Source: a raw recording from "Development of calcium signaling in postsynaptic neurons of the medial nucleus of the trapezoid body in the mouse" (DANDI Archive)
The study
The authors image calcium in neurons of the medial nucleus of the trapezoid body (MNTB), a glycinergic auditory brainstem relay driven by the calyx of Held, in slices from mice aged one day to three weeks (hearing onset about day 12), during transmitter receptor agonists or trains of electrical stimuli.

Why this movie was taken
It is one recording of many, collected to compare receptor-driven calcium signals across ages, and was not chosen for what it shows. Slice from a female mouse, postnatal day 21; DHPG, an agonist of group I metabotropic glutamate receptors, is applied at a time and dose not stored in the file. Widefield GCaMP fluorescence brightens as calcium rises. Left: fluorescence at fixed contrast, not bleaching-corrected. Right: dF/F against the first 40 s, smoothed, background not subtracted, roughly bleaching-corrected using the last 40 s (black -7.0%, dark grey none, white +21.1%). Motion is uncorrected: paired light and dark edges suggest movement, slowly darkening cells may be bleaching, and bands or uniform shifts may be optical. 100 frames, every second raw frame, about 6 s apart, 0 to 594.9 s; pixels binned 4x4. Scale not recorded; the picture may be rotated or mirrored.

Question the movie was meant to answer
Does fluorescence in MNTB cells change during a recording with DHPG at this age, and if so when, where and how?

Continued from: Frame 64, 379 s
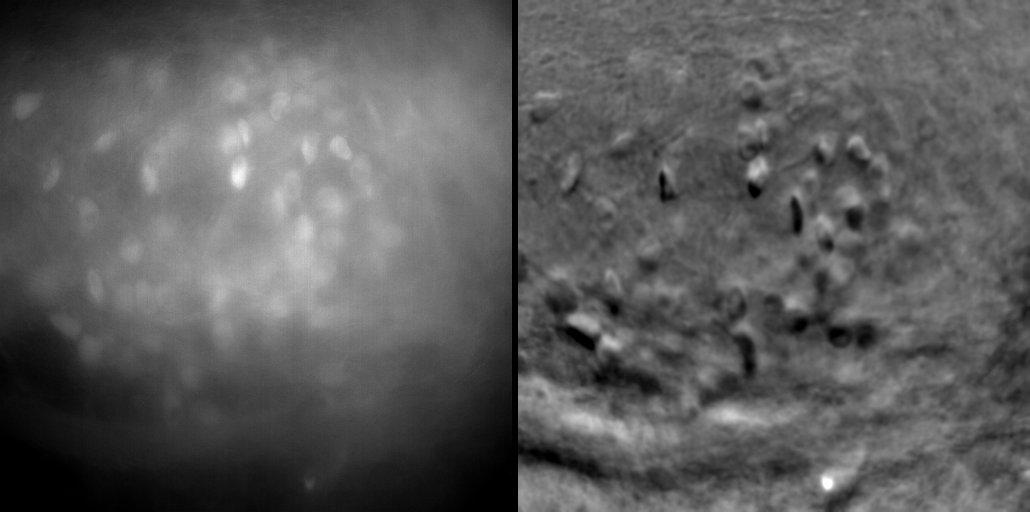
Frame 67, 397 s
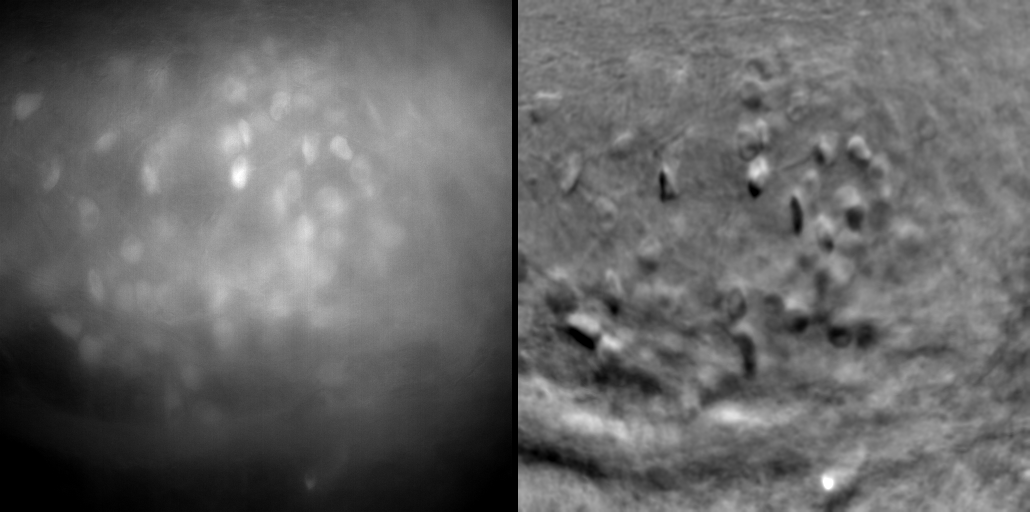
The brightest soma completes its whole-body brightening by about 391 s, roughly 3% above its earlier contrast, and then levels off. A sustained calcium rise in one cell is possible, but a settled change in focus would also hold steady. The other labelled somata keep the same edge pairs in dF/F and none newly fills in, so no shared store release or calcium entry driven by group I receptors is visible.

The upper and lower margins dip at 385 s and recover by 397 s, while the somata are not dimmed at all, so that fluctuation is optical. Across the whole interval the field gains 1 to 2%, slightly more in sparsely labelled tissue beyond the dark disc. The disc, the blurred patch and the ringed cell near the nucleus border keep their form and contrast throughout.

My notes have passed over one compact spot, smaller than a soma, in the dim tissue beyond the nucleus border. It is strongly bright in dF/F but faint in the raw image, where it sits at the end of a faint strip, and it is steady here. A calcium-loaded process or small cell is possible, but a shifted particle would look similar, and it is not evidence of a principal-neuron response.

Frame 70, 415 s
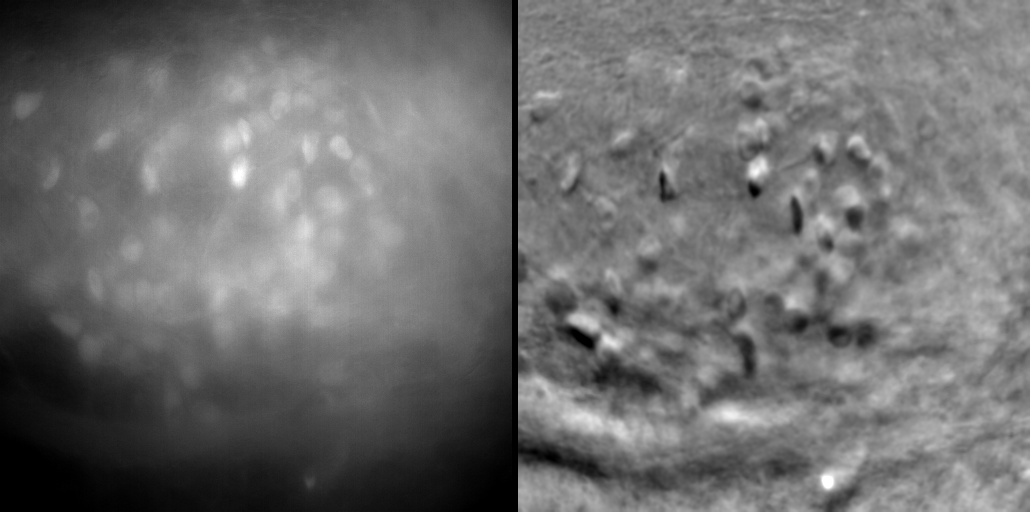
The MNTB neurons did not visibly change their calcium between 397 and 415 s. The brightest soma holds its raised level, the other labelled somata keep the same edge pairs in dF/F, and none newly fills in. Fluorescence across cells and cell-poor tissue climbs together by about 1% more, without cell outlines. The ringed cell near the nucleus border, its dark partner, the dark disc and the blurred patch all hold their form and contrast, so neither recovery nor a new response is under way.

In other neurons, group I receptor calcium signals often last many seconds, and a sustained one should be visible even at this frame spacing. The absence of a shared signal fits weak coupling in mature cells, empty stores or DHPG that has not yet arrived. The brief pair at 174 s shows that some labelled profiles here can report a change of 1 to 2%, but the movie has not shown that the principal neurons as a group would report a rise if one occurred.

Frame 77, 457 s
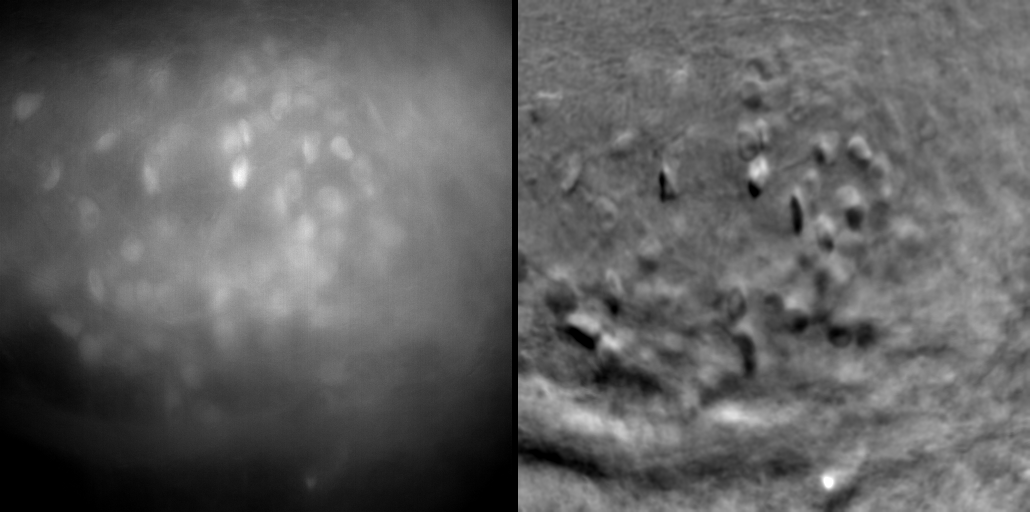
The MNTB neurons still show no new calcium rise of their own through 457 s. The brightest soma holds its raised level, other labelled somata keep their edge pairs in dF/F and none newly fills in, so no shared store release or calcium entry driven by group I receptors is visible.

The margins dip at 421 s, and the whole field is brightest at about 427 s, ending a climb of 4 to 5% that began after 361 s. It then declines to below its 415 s level by 457 s. A rise over about a minute is slow enough for a tissue response, but somata and the neuropil between them gained equally, as they did in the abrupt steps, so a change in illumination is more likely than a slow calcium wave in the network.

A few somata on the far side of the nucleus lose part of their bright rim by 433 s, regain it around 445 s and lose it again by 457 s. Only the outlines change, so small back-and-forth movement of the slice is more likely than calcium oscillations, which should brighten whole cell bodies.

The dark disc, the ringed cell and its dark partner keep their form and contrast, with no recovery.

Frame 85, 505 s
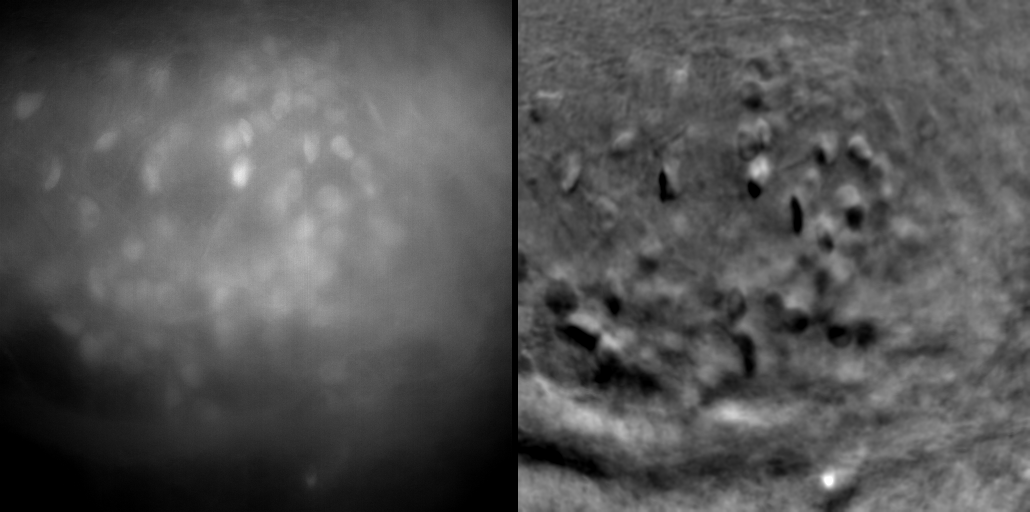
The MNTB neurons still show no new calcium rise of their own through 505 s. Labelled somata keep their edge pairs in dF/F and none newly fills in, so no shared store release or calcium entry driven by group I receptors is visible. Some bright halves weaken slightly while their dark partners persist, including in the brightest soma, which keeps most of its raised level. Bleaching or a small focus shift probably explains this, since a real calcium fall should darken whole cell bodies.

Fluorescence partly recovers around 481 s, then falls by 499 s and stays low at 505 s. Somata, neuropil and cell-poor tissue follow together, as in earlier flicker.

The dark disc, the ringed cell and its dark partner look darker at the end, mostly with their surroundings, and none recovers. Beyond that pair, a thin dark streak in cell-poor tissue becomes somewhat clearer. It has no soma shape, so it is probably a fibre bundle or vessel shifting slightly rather than a neuron losing calcium.

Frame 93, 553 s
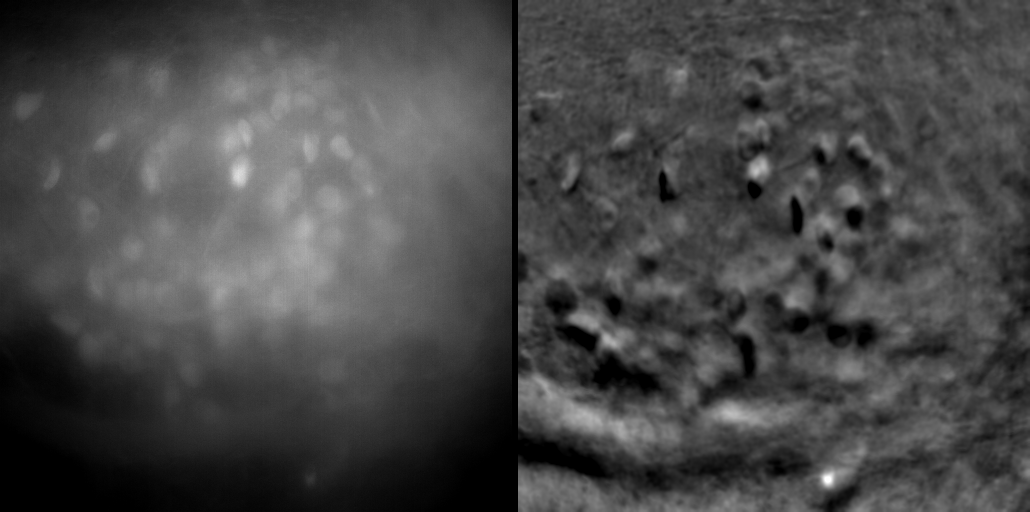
The MNTB neurons still show no new calcium rise of their own through 553 s. Labelled somata keep the same edge pairs in dF/F, the brightest one keeps its raised level and none newly fills in, so no shared store release or calcium entry through group I receptors is visible, and the slice is almost still.

Fluorescence falls by 523 to 529 s, recovers by about 1.5% through 541 s and falls again by 553 s. Somata and neuropil share this course, but the loss is greatest in sparsely labelled tissue at the outer margin, beyond the ringed cell, its partner and the dark streak. Neuronal calcium extrusion should instead follow the labelled cells, so uneven illumination or stray light remains more likely. The ringed pair and the dark disc keep their form without recovering.

The bleaching correction could partly hide a slow rise shared by the whole tissue and lasting to the end, but a sustained rise confined to certain somata should still stand out from their surroundings.

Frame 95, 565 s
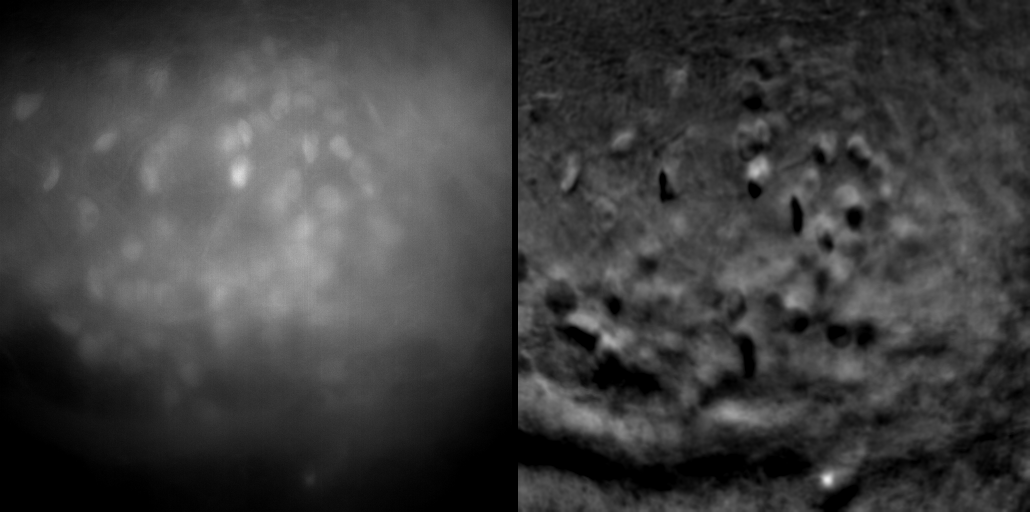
The MNTB neurons still show no new calcium rise of their own through 565 s. Labelled somata keep their edge pairs in dF/F and none newly fills in, so no shared store release or calcium entry through group I receptors is visible, and the slice is nearly still.

Fluorescence barely changes at 559 s, then the dim tissue around the upper and lower margins drops by about 5% in one step at 565 s, while the field among the labelled somata does not change. That is the reverse of what neuronal calcium extrusion should give, so a fall in stray or lamp light remains more likely.

The dark disc, the ringed cell and its partner keep their form. The paler part of the ringed cell lies to one side within a thin rim. MNTB neurons often have off-centre nuclei, so a GCaMP-poor nucleus is still possible, but this asymmetry fits displacement at least as well.

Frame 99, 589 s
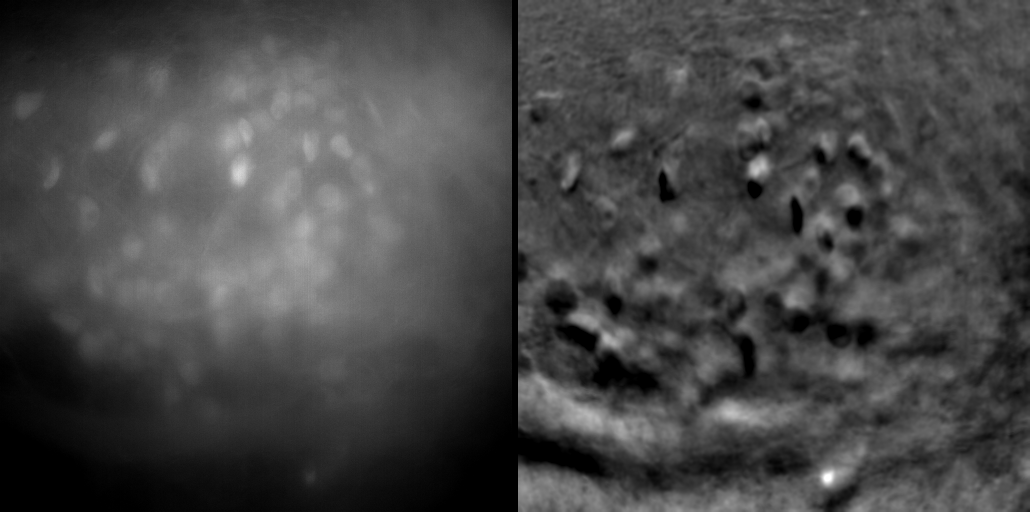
The MNTB neurons show no new calcium rise of their own through 589 s. Labelled somata keep the same edge pairs in dF/F and none newly fills in, so these last frames bring no late store release or calcium entry through group I receptors.

The upper and lower margins regain most of what they lost at 565 s by 571 s, while in that same step the field among the somata dims by about 1.5% and regains only part of it by 589 s. Opposite changes at the margins and in the nucleus, shared by somata and neuropil, again fit fluctuating lamp or stray light better than calcium. The dark disc, the ringed cell and its partner keep their form without recovering. Defocus explains the ringed pair well, while for the disc lower resting calcium, lost indicator and a change in depth stay open.

Near its end, then, the recording shows movement, flicker and a few single-cell changes but no convincing shared DHPG response. Weak mGluR coupling at P21 is one explanation. Without an application time, or a stimulus shown to brighten these cells, failed delivery, empty stores or insensitive GCaMP remain possible, as does a response too small or brief to separate from the movement.

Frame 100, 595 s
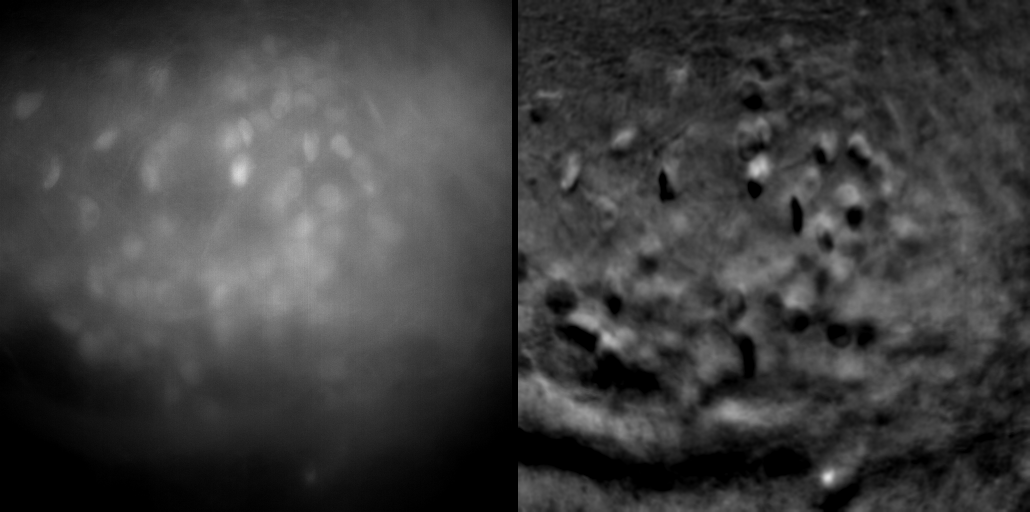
The MNTB neurons end the recording without a shared calcium rise. In this last step labelled somata keep their edge pairs in dF/F and none newly fills in, so neither store release nor calcium entry through group I receptors is visible. The dim upper and lower margins drop by about 4 to 5%, while the field among the somata stays level or rises slightly, as a loss of lamp or stray light at the edges would produce, and opposite to calcium extrusion by the labelled neurons.

The ringed cell and its partner keep their form. Several other dark profiles, some slender, have no equally bright partner. The slender ones have widened and blurred as they faded, so most have probably left focus; bleaching or lost resting calcium is possible, and none shows an mGluR-type rise.

Because the bleaching correction uses these last frames, the near-baseline field average is imposed and says nothing about recovery. The movie fits weak DHPG coupling at P21 but cannot establish it without a known application time or a positive control within the recording.

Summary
MNTB principal neurons convert calyx of Held input into glycinergic inhibition. In many neurons, DHPG-activated mGluR1/5 signals through Gq to release stored calcium or open entry pathways, and mGluR5 has been reported on both sides of the synapse in MNTB (PMC13648617). GCaMP labels a few dozen somata here at P21. The slice drifts throughout, least in the upper nucleus and several times more beyond the lower border, and it tilts, so some cells sharpen while others, including slender somata and a ringed pair, widen and blur. Against this background a few cells change on their own. One faint soma loses about 3% of its signal between about 48 and 90 s and leaves a lasting dark disc; a patch near the nucleus border does the same from 180 s. Two neighbouring faint profiles brighten together at 174 s and fade by about 240 s. The brightest soma gains about 3% across its whole body between about 340 and 391 s and largely keeps it, while a few far-side somata brighten gradually as they sharpen. Dips confined to the margins and whole-field steps shared equally by somata and neuropil are probably optical.

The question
Fluorescence changes in single cells, but I found no convincing shared DHPG response in MNTB cells. This answers the question partly: a large, sustained rise shared by many somata is unlikely, whereas small, brief or single-cell responses remain possible. The 174 to 198 s frames hold the best candidate, a transient of up to about 1.5% in two profiles that the principal neurons do not join. A slow climb of 4 to 5% from 361 to 427 s affects somata and neuropil equally, so illumination is likelier, but the bleaching correction could also hide a slow shared rise. In an AMPA recording from the same mouse about twenty somata fill in by roughly 1 to 6% above their surroundings, so GCaMP in this animal can report a somatic rise, although not necessarily in this field. In a postnatal day 8 DHPG recording the whole field brightened by up to about 19%, outside somata too, so a diffuse response need not outline cells. Weak receptor coupling at P21 fits, but without an application time failed delivery and empty stores remain possible.

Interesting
First, the two profiles at 174 s switch on within one frame and decay over about a minute. I am fairly confident that this is a calcium transient, but not of its cause or cell type. Spontaneous glial or neuronal activity and a sparse DHPG response are all possible; repeats with vehicle, receptor blockers and a glial marker would separate them.

Second, the disc soma and the patch near the border lose their signal within about half a minute and do not regain their earlier level by the end, while labelled cells beside the disc hold theirs. Falling resting calcium, indicator escaping from a damaged cell and a local change in depth all fit. A viability dye with a calcium-insensitive marker would test this.

Third, the brightest soma fills in late, with little change in most cells around it. A slow calcium rise in one cell is possible, but focus is not excluded and my confidence is low; registered z-stacks with ratiometric calcium imaging would decide.

